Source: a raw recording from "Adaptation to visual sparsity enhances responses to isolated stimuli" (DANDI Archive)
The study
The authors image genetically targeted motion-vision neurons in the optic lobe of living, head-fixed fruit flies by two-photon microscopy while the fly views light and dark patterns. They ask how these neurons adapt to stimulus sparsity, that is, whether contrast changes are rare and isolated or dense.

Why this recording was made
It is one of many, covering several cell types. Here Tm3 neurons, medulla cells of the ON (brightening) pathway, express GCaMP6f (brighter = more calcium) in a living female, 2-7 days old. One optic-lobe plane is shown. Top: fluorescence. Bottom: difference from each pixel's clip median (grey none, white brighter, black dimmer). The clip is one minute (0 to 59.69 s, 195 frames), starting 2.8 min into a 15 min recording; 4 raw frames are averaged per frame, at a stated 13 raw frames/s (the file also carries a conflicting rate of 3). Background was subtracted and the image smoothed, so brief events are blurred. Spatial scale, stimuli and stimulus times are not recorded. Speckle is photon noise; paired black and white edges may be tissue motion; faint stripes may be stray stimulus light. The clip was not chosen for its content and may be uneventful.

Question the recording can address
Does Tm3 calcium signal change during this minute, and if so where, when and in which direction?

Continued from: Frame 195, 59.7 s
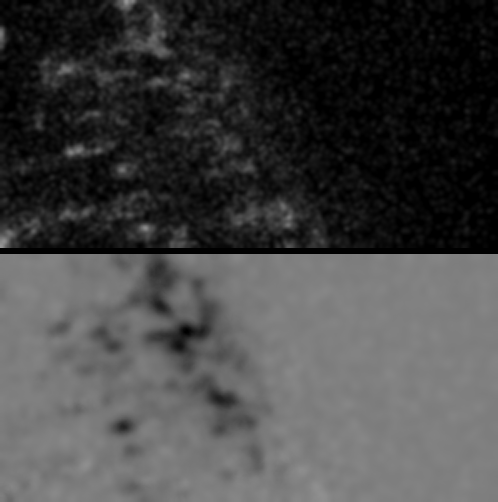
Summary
Tm3 neurons relay brightening through the retinotopic medulla. In other work, light hyperpolarizes L1, its glutamatergic inhibition lifts, and Tm3 depolarizes and excites T4, putatively with acetylcholine; GABA-mediated inhibition also shapes the ON response [PMC6845231]. Here GCaMP6f reports repeated calcium rises and falls in Tm3 processes and a band of arbors, many within a second. Strong rises come at about 5.8, 10.5, 14.5, 19.4, 28.6, 31.4, 32.6, 34.8, 35.7, 39.7, 40.9, 45.8, 47.4, 52.9 and 55.4 s, with arbor signal averaging 39–86% above median. Between them calcium usually returns near or below median, reaching deep shared troughs, about 70–75% below median, at 0.9, 12.9–13.5, 23.1–24.0, 25.8–27.4 and 58.8–59.1 s. The same arbors stay in place.

Activity is staggered in a way that reverses. Until about 24 s the processes and inner band lead, and the outer margin and far end follow by roughly 0.2 s. After the 25.8–27.4 s trough the outer parts usually lead by roughly 0.25 s, with an exception at 56.9–57.5 s. No fixed delay explains this; brightening reaching columns in a different order is a likely cause. Large responses persist late, so progressive weakening is not evident. Light, L1, GABA and T4 were not measured here, so their roles are inferred.

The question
Partly answered. GCaMP6f signal clearly changes in both directions, in the Tm3 processes and across the band, while the unlabelled tissue stays near zero. Arbors are below median at 0.0 s, mildly and unevenly low at 18.8 s, far above it at 32.6 s, mildly low at 52.3 s while many processes stay near median, and low again at 59.7 s, most strongly in mid-band. The size, speed and recurrence in the same places make calcium change the best reading. The tissue barely moves in the plane and residual arbors stay sharp in the deep troughs, so focus loss is unlikely there, although small axial shifts could add to fine spatial differences. The movie cannot show that stimuli caused any event, or how sparsity adapts Tm3, because stimulus times are missing. Absolute speeds rest on the stated frame rate.

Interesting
First, the order of activation reverses across the long trough: outer parts lag before it and lead after it. This could be light features crossing columns in a new direction. Confidence is high for the reversal and moderate for the cause, because each step is only about one frame. Mapping each arbor's receptive field, then moving bars both ways, should reverse the order predictably.

Second, Tm3 signal repeatedly falls to a similar floor, near 0.9, 13, 23–24, 26–27 and 59 s. Tm3 may hold resting calcium that darkness removes, giving T4 tonic excitation. Confidence is moderate: focus loss is unlikely, but darkness was not recorded. Controlled dark steps with a calcium-independent second fluorophore, with and without L1 silencing and GABA block, would test it.

Third, two pairs about 0.9 s apart (34.8 and 35.7 s; 52.9 and 53.8 s) both show a second peak about three-quarters of the first, while a pair about 1.5 s apart (45.8 and 47.4 s) is nearly equal. This may reflect brief depression or stimulus strength. Confidence is low, because there are few pairs and averaging blurs peaks. Paired flashes of fixed contrast and varied interval, imaged faster, would separate them.

